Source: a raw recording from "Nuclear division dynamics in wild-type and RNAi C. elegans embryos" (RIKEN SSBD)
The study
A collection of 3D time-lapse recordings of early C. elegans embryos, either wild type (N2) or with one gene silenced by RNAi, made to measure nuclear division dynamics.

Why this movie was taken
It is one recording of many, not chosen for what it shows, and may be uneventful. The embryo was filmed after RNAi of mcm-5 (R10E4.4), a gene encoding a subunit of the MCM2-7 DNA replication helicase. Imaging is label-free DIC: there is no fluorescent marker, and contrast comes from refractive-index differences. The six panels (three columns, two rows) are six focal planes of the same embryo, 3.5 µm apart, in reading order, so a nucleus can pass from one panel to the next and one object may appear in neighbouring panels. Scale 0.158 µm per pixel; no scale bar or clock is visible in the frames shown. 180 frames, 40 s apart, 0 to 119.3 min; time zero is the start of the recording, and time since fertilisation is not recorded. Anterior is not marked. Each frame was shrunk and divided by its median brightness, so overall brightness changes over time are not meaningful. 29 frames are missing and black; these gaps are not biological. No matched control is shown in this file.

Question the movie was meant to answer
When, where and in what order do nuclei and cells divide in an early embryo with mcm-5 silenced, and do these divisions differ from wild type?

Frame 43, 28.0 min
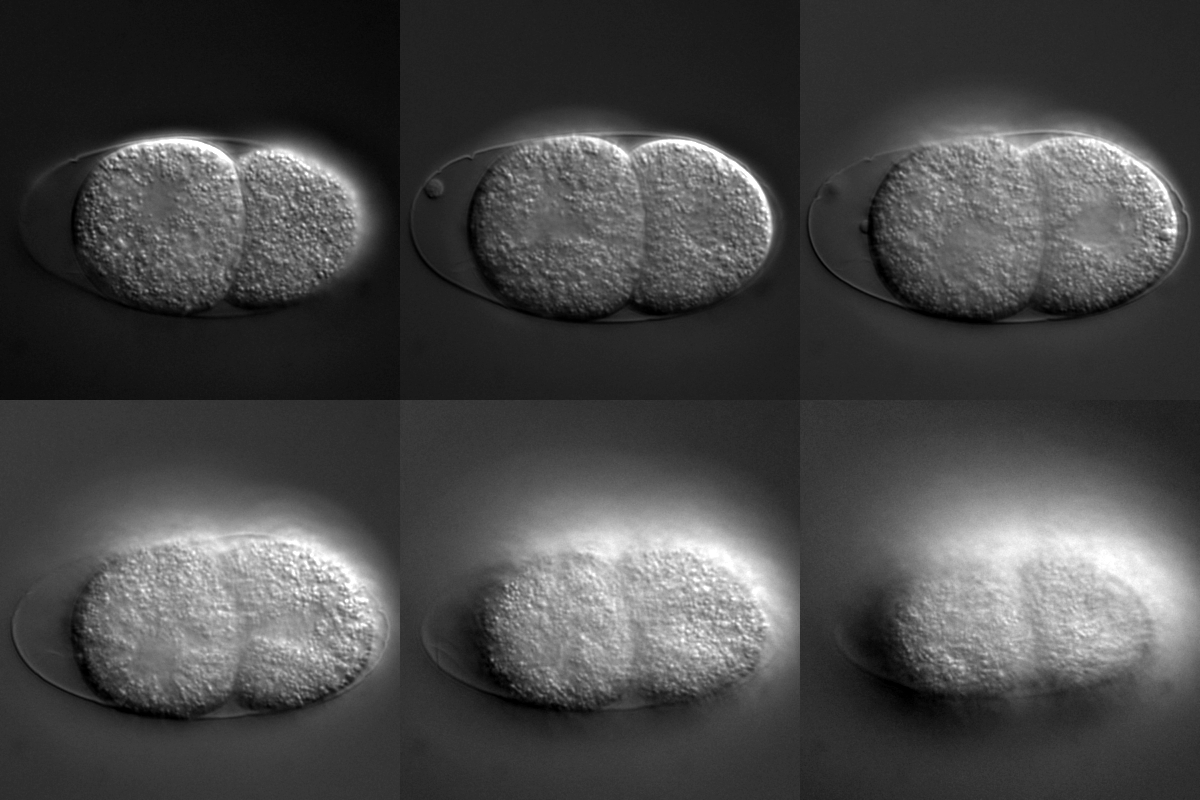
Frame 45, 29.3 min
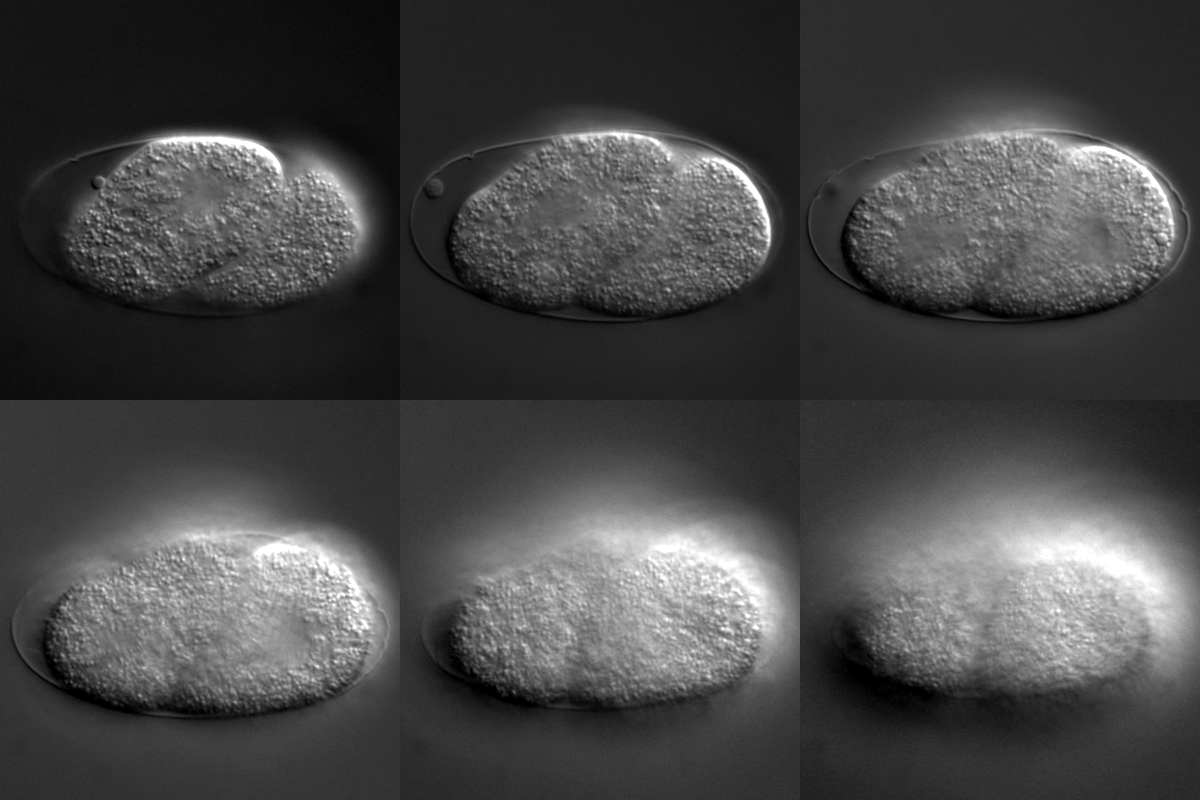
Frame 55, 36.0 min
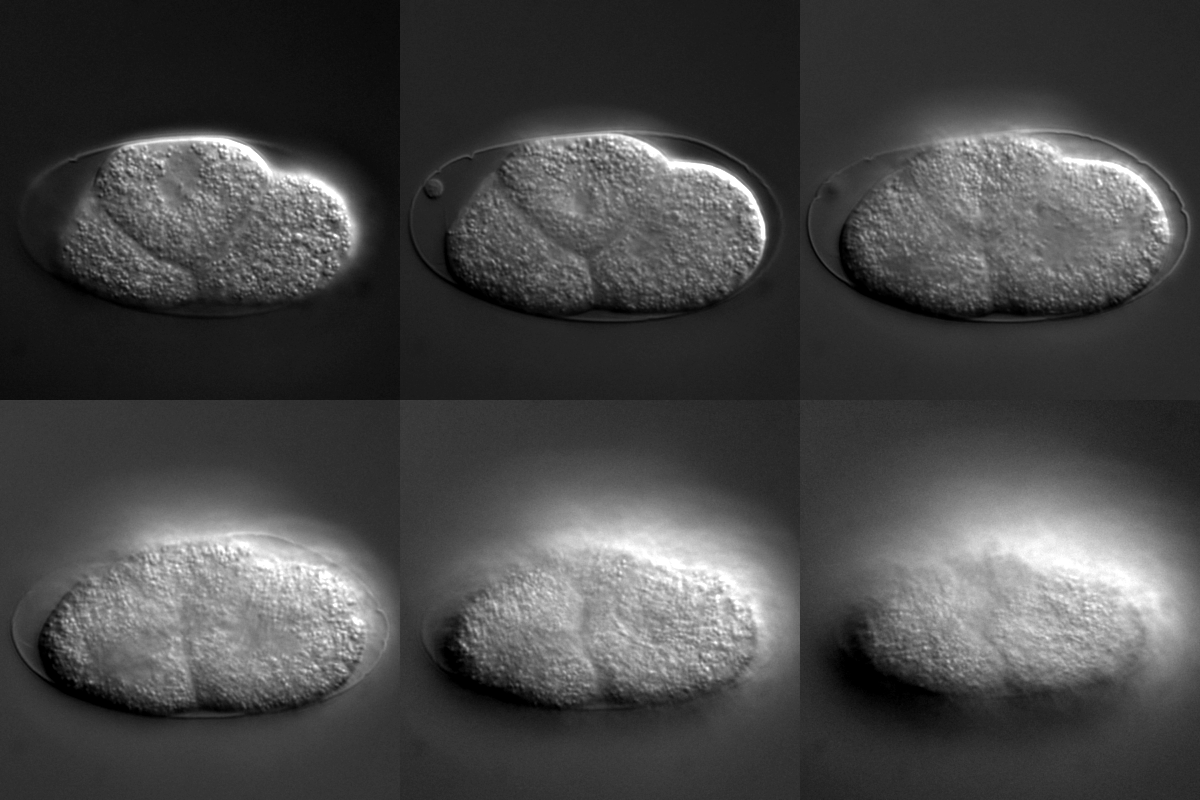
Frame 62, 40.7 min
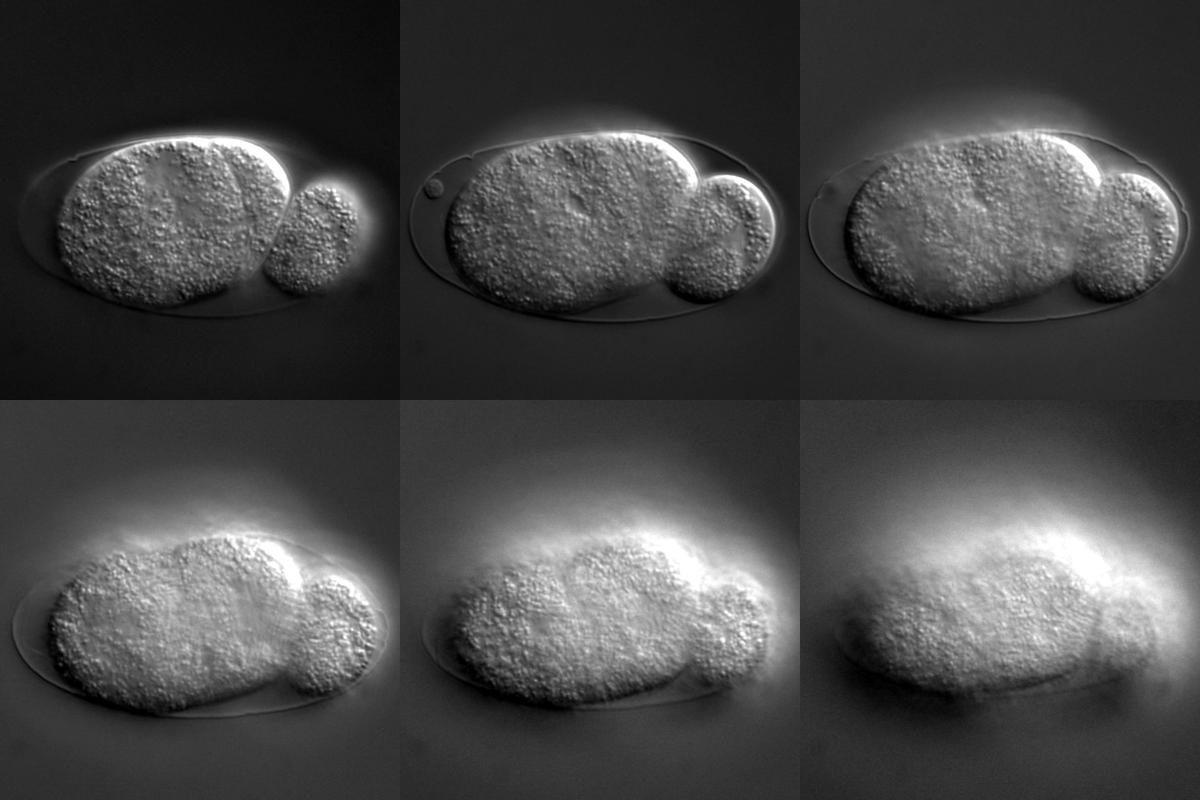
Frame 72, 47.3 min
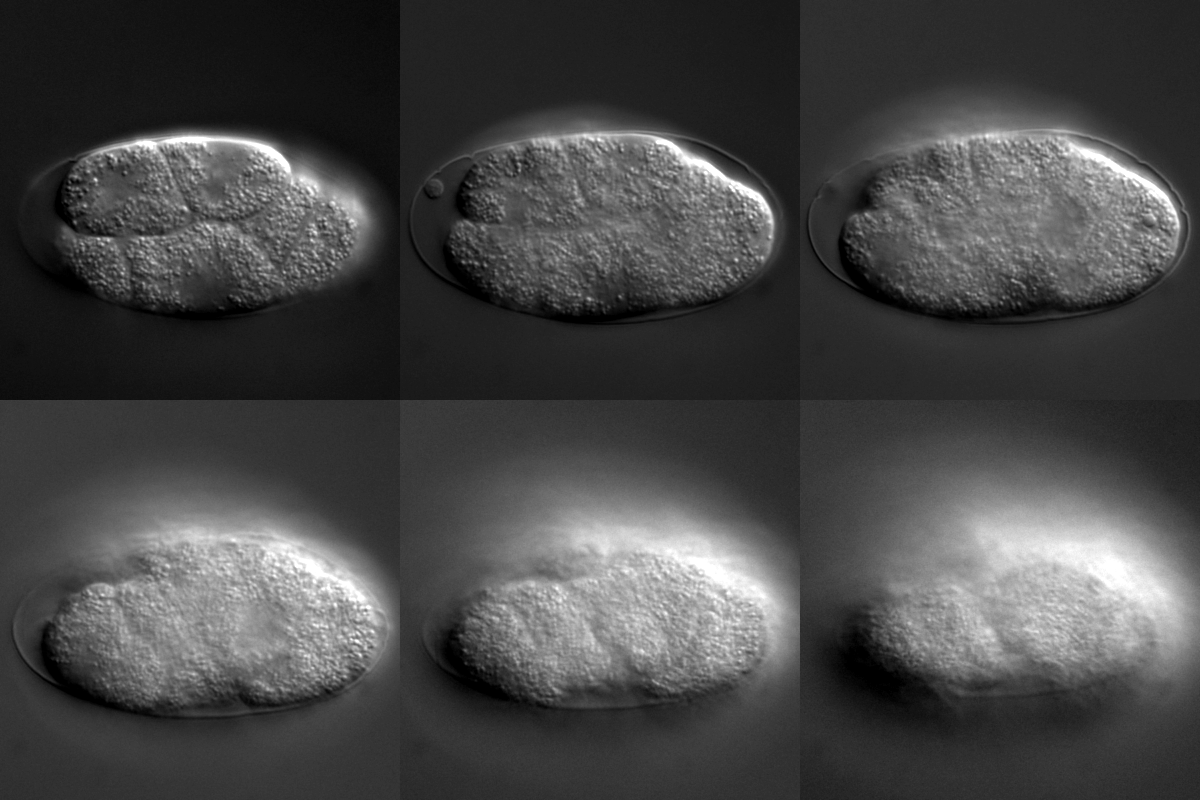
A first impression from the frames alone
Two contacts of different ages fade together within about 3 min, while P1 is cleaving. Seen: at 37.3 min both contacts can be traced, and even in the deepest plane the cell behind ABa stands out as a sharp-edged dome. By 40.7 min most of these edges are gone or faint, and granules look continuous within one outline. The AB-P1 contact had lasted over 20 min, so it should long have been sealed. Inference: a retained bridge could have kept that first partition open, and tension from P1's furrow, or ABp and EMS relaxing, then opened it. The trigger would be mechanical, which differs from each furrow simply failing on its own schedule. Tilted membranes and light damage remain alternatives, and a second mcm-5 embryo keeps four outlined cells.

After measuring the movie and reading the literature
Cell borders fade as a neighbouring cell divides
In one of two worm embryos depleted of a DNA-copying protein, borders between three of the four cells faded within about three minutes as the fourth cell pinched off, but these label-free images cannot decide whether the cells really joined or the borders only shifted and tilted.

An embryo short of the MCM helicase enters mitosis with incompletely copied DNA; depleting MCM-7 gives massive anaphase bridges (PMC4521082), and bridges can make a furrow regress (PMC8699595). Did that open cell borders here, pulled by P1's cleavage? The decisive tests, membrane marker and dye transfer, cannot be run on DIC, and the one further test I could run came out mixed.

Seen, in 1 of 2 mcm-5 embryos: the ABa-ABp border leaves its old position in planes 1-2 between frames 58 and 60, and the ABa-EMS border fades by 61-62 in lower plane 5 and plane 6. Granules stay sharp, so defocus is not the cause. Searching the whole cell mass for any edge, plane 1 has none of its former strength in 3 of 3 frames at 60-62. Plane 2, however, shows no net loss, and at 62-64 both planes contain edges to the right of the old border. An upper edge in plane 5 never fades. By frames 70-72 a near-normal cross of AB descendants is outlined. Intact membranes that shifted and tilted would explain these last points.

By eye only, the ABp-EMS border is lost one frame earlier, between 56 and 57. If so, the reader's two contacts were by then one interface, and one opening would suffice.

Controls: four wild types keep a four-cell outline through interphase in plane 3, but only two were viewed in all planes, at a few frames. The one wild type measured loses its contact by the same fixed search when its cells divide, without fusing. The second mcm-5 embryo keeps its AB-daughter contact.

Could the data format produce this? Shrinking and dividing each frame by one median cannot erase a border, but planes 3.5 um apart, 40-s steps and the missing frame 59 can hide a tilting one. My displays are locally normalised.

I put true opening at about 0.5 and shift or tilt at 0.4. Chromatin bridges (0.35) and a mechanical trigger (0.2) are inferred and untested. Nuclear clearings near the AB-P1 contact suggest a tether, but the unaffected mcm-5 embryo has them too.

The record reports no phenotype; no source paper was retrieved. The nearest paper opened, PMC5820297, already shows persistent bridges and failed cytokinesis in such embryos. Only reopening of an older partition during a neighbour's cleavage would be new, and it is not shown.

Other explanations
1. Shift or tilt of intact membranes: about 0.4. For: edges at 62-64 right of the old border in planes 1-2 and no net edge loss in plane 2; persisting plane-5 edge; wild-type precedent at division; cells re-outlined by 70-72. Against: no edge in plane 1 for three frames; loss at the old position also in lower plane 5 and plane 6; notches smooth out by eye.
2. Each furrow failing on its own schedule (within true opening): about 0.15. For: AB's furrow is only about 9 min old. Against: ABa-ABp and ABa-EMS sides fade in the same window, though a shared interface explains that.
3. Light or handling damage: about 0.05-0.1. For: laser fusion of AB and P1 is possible (PMC3254656). Against: the embryo keeps dividing. Wild types come from other dates (file names), so equal light is not established.
4. Defocus, drift or splice: below 0.05; granule contrast is steady and eggshell in place.
5. Sick embryo or off-target RNAi: cannot be excluded with 1 of 2.

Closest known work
Nearest opened: PMC5820297 (LEM-3, 2018; passages). Same: loss of an MCM subunit (MCM-7) in early C. elegans embryos; in lem-3 mutants on 10% RNAi bridges persist into the next division in 12/12; cytokinesis fails in 32% of 19 lem-3; slx-4 embryos. Differs: fluorescent markers, lem-3 backgrounds, and no reopening of an older partition during a neighbour's cleavage in the passages read. That order of events is all that would be new, and it is not proven here.
PMC4521082 (passages opened): mcm-7 RNAi, massive anaphase bridges, cut phenotype; no four-cell partition loss in passages read.
PMC8699595 (review; passages opened): bridges can end in furrow regression.
PMC13743039 (passages opened): lem-3 bridges join postmitotic neurons; mcm-7 knockdown raises frequency.
PMC3254656 (passages opened): laser fusion of AB and P1.
PMC5058509 (passages opened): replication stress delays P1 more than AB.
PMC8160109 (passages opened): review of bridge fates.
Bembenek et al. 2013 (condensin, chromatin bridges, cytokinesis failure in C. elegans embryos): seen only as a citation, not opened.

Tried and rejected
- Free edge search: supports loss only in plane 1; plane 2 goes against; planes 4-5 and the plane 1-2 negative control uninformative.
- First wild-type template: barely above background though the contact is visible; not used.
- Granule motion: too sparse and scattered for any conclusion.
- Outline segmentation for notch depth: followed the eggshell, missed visible furrows; discarded, so notch smoothing is by eye.
- ABp-P1 template: failed when the border was visible; discarded.
- AB-P1 template in the second mcm-5 embryo: weak from the start and at or below background from frame 49 in planes 2-3; not interpretable.
- Global focus loss: tested, rejected.

